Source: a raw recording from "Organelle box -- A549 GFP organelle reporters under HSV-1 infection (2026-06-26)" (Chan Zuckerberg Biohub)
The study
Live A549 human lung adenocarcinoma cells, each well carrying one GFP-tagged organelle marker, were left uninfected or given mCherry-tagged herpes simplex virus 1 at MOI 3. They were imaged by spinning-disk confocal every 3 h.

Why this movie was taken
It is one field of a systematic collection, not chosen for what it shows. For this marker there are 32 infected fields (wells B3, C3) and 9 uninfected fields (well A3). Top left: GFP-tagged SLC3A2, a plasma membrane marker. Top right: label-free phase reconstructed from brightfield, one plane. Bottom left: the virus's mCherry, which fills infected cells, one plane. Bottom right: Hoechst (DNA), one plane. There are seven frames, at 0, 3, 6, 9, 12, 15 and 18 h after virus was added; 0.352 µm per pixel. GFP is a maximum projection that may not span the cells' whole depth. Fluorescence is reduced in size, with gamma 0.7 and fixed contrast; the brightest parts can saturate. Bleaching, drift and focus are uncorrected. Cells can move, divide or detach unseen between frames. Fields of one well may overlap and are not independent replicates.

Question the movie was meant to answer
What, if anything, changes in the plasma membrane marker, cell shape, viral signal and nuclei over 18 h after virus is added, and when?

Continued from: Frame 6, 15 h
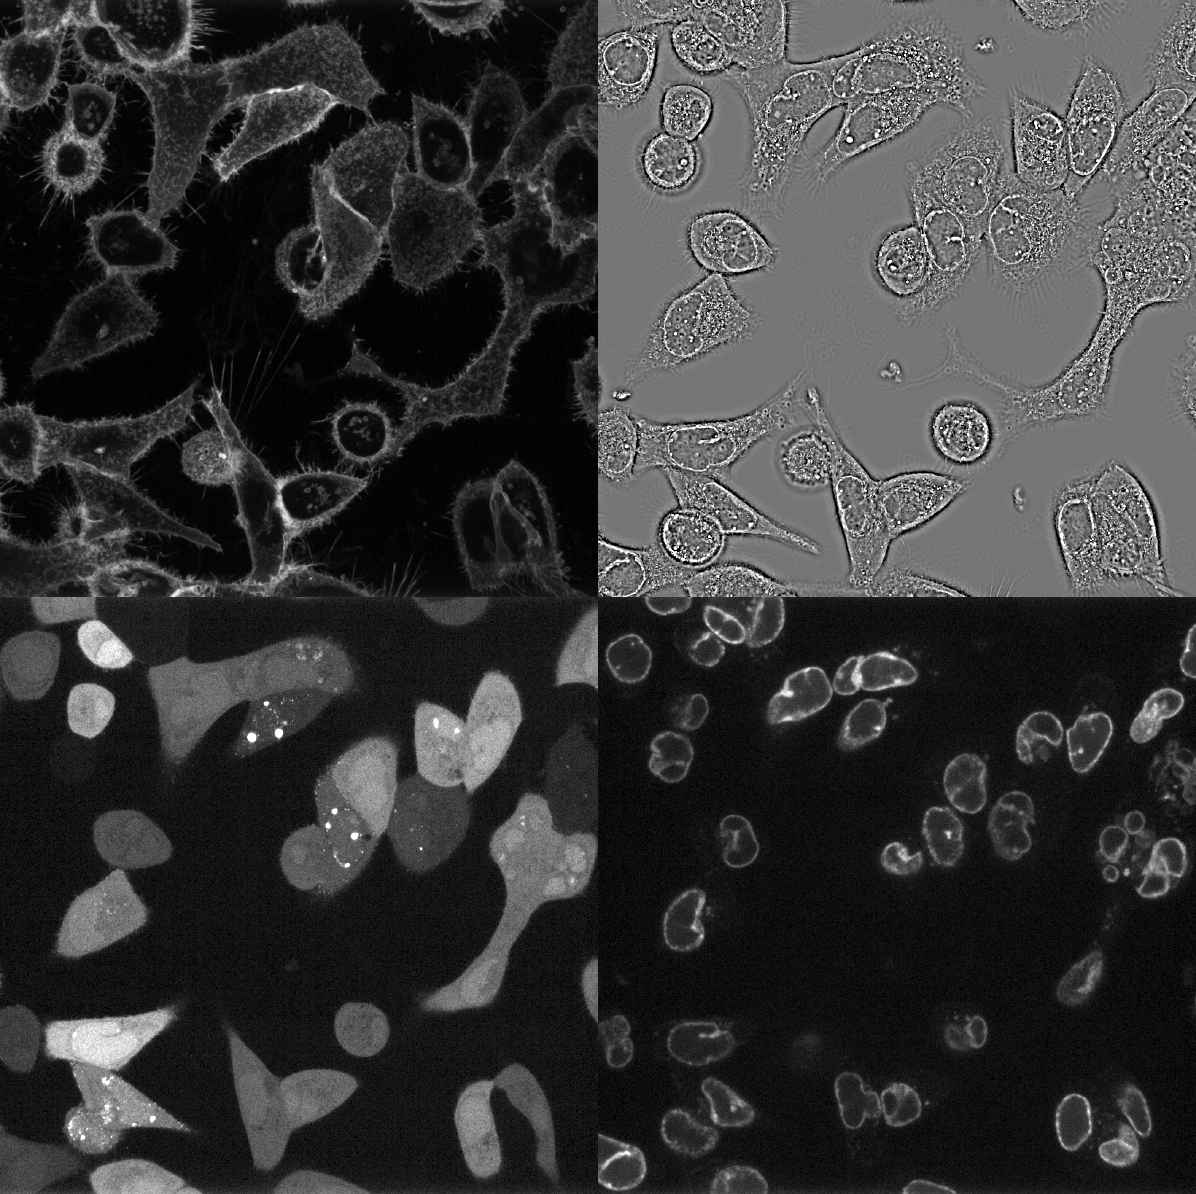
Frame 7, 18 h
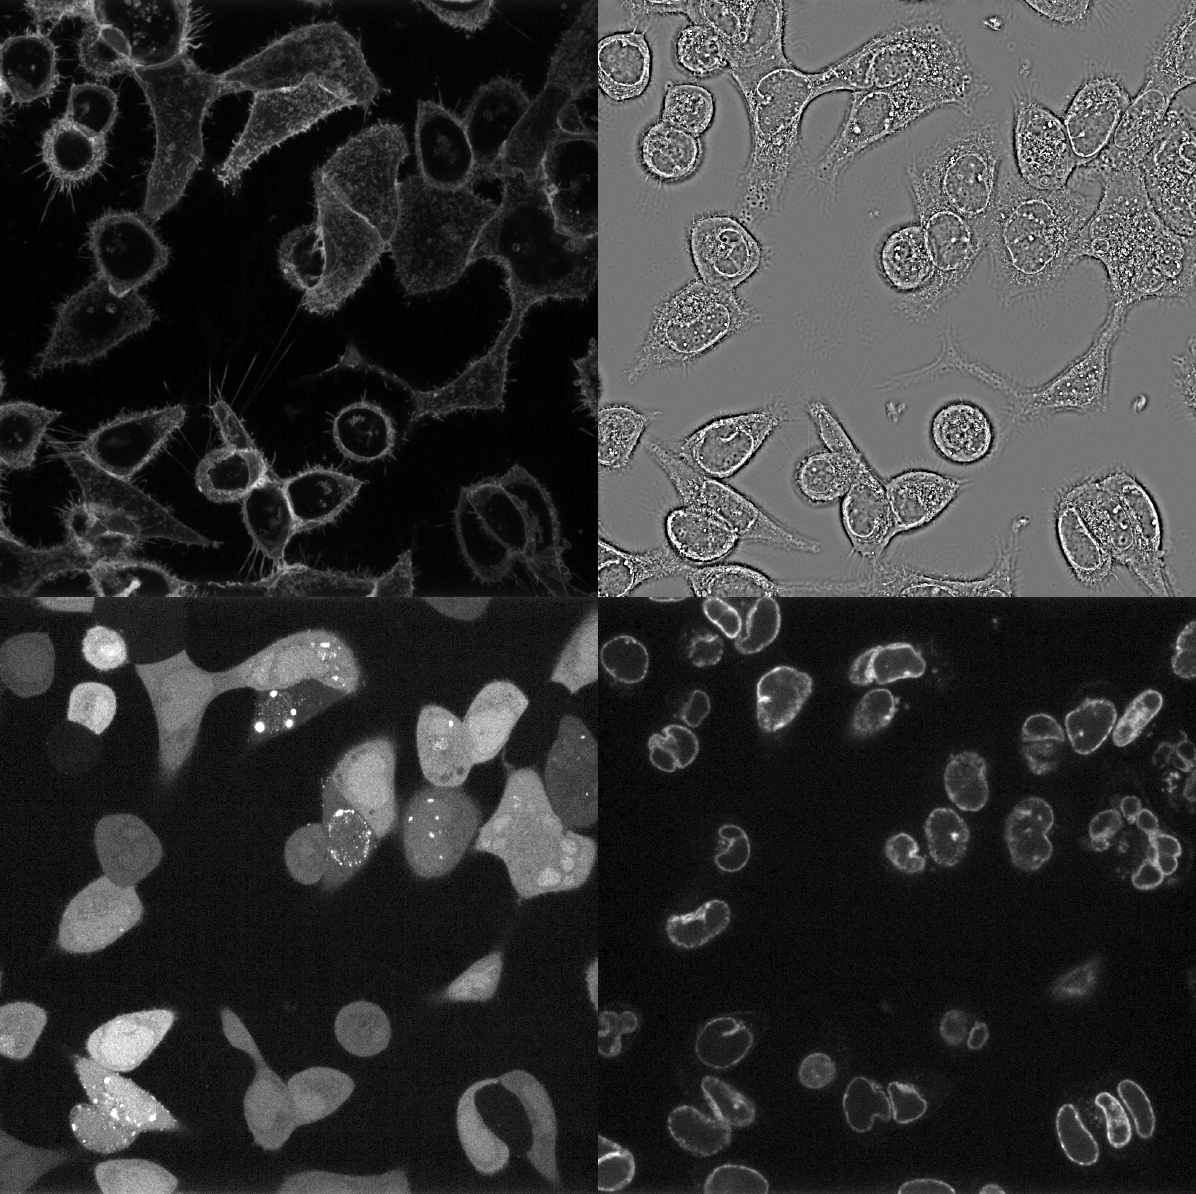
The evidence for fusion has split. In the upper island, the two flat cells have brightened and still share mCherry through a narrowed neck, so cytoplasmic continuity remains plausible. The multinucleate-looking cell and its angular partner now keep only a thin strand with little visible mCherry. This weakens the case for stable fusion there, although a fused body could stretch apart. The larger partner's DNA bodies now form a ring-like cluster.

The collapsed club, suspected dead at 15 h, now has a clear SLC3A2 rim and a compact, unfragmented nucleus without detectable mCherry, so temporary lifting out of focus is likelier. Meanwhile, the bright tapered cell has retracted into an almond shape.

In one flat cell, large mCherry bodies have given way to many puncta tracing the nuclear rim, while a neighbour keeps its large bodies. Irreversible coalescence is therefore not universal; remodelling at the nuclear envelope or a changed focal plane could explain both directions.

Rimmed, often indented nuclei persist. SLC3A2 still outlines nearly every cell, but much more dimly: rims of three early-rounded cells are about 40–50% below their 6 h level, and marker per area of cells is about a third of its 0 h value. Uninfected fields keep about 80–130%, so bleaching cannot explain most of this. Reduced synthesis under viral host shutoff is a plausible cause; removal from the surface is another, and changed cell height contributes.

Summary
HSV-1 expresses its genes in the nucleus, so a cell's response follows how far its infection has progressed. At 0 h these A549 cells lay spread in islands, outlined by SLC3A2. Some had contracted by 3 h and many by 6 h, leaving SLC3A2-lined fibres on the substrate as adhesion probably weakened; uninfected fields stayed flat and closed their gaps. Viral mCherry appeared in about a fifth of cells at 6 h, over half at 9 h and nine in ten from 12 h, brightening cell by cell. From 6 h, and widely by 9 h, DNA moved into nuclear rims and strands around dark spaces, as expected if viral replication compartments displace host chromatin (PMC6832731); no viral protein was labelled to confirm this. Contraction proved reversible: several cells re-spread from 9 h while producing mCherry, and others retracted late. SLC3A2 stayed at the surface but dimmed progressively, with internal patches in some cells from 9 h. By 18 h nearly all cells were infected, yet attached and intact, without obvious mass lysis. Nuclear number stayed steady and no mitosis was seen, while nuclei roughly doubled in two uninfected fields.

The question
This movie answers most of it once uninfected fields are compared. Viral signal is clearest: none at 0–3 h, a minority at 6 h, most from 12 h. Nuclei change from filled ovals (0 h) to rimmed, often indented forms (6–9 h onward): none had a rim brighter than its centre at 0 h, 29% at 6 h and more than half from 12 h, against 0–4% in two uninfected fields. Cell shape changes first (3–6 h). Contraction precedes mCherry in many cells and partly reverses, but uninfected fields round only at mitosis, so imaging stress is not the cause; the inoculum itself remains possible because mock treatment is not described. SLC3A2 stays on nearly every cell's surface, but its signal per area of cells falls to about a third by 18 h, while three uninfected fields keep about 80–130%. Bleaching is therefore a minor factor. Rims of three early-rounded cells still lose 40–50% from 6 to 18 h, so rounding alone does not explain it; whether synthesis falls or marker leaves the surface is unresolved.

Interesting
1. Two flat cells share mCherry through a neck at 15 and 18 h after a sharp step at 12 h, while other touching cells keep sharp boundaries. This could be selective, glycoprotein-driven fusion. Confidence is low to moderate, because another pair equalised its mCherry across an intact SLC3A2 seam; bleaching mCherry in one cell and watching for refill, with a gB-null virus as control, would test it.

2. In one cell mCherry forms puncta over the nucleus (9 h), large bodies near its margin (12–15 h), then puncta along the nuclear rim (18 h). Nuclear or nuclear-envelope deposits fit better than scattered lysosomes. The change is clear, its identity uncertain; lamin and LAMP1 co-imaging, faster z-stacks and mCherry expressed without virus would help.

3. Only one followed cell, the former club, lacks detectable mCherry at 18 h, with a compact, filled nucleus. A cell wedged between two bright neighbours and a late-rounding cell are only dimly positive. They may be late, partly silenced or resisting through interferon; the club may have escaped infection. Confidence is moderate that they differ, low on cause; ICP4 or ICP8 staining, viral-genome FISH and interferon-pathway inhibition would separate these. The late-rounding, dim cell also kept its SLC3A2 rim from 9 to 18 h, suggesting that marker loss follows infection, though one cell cannot show this.

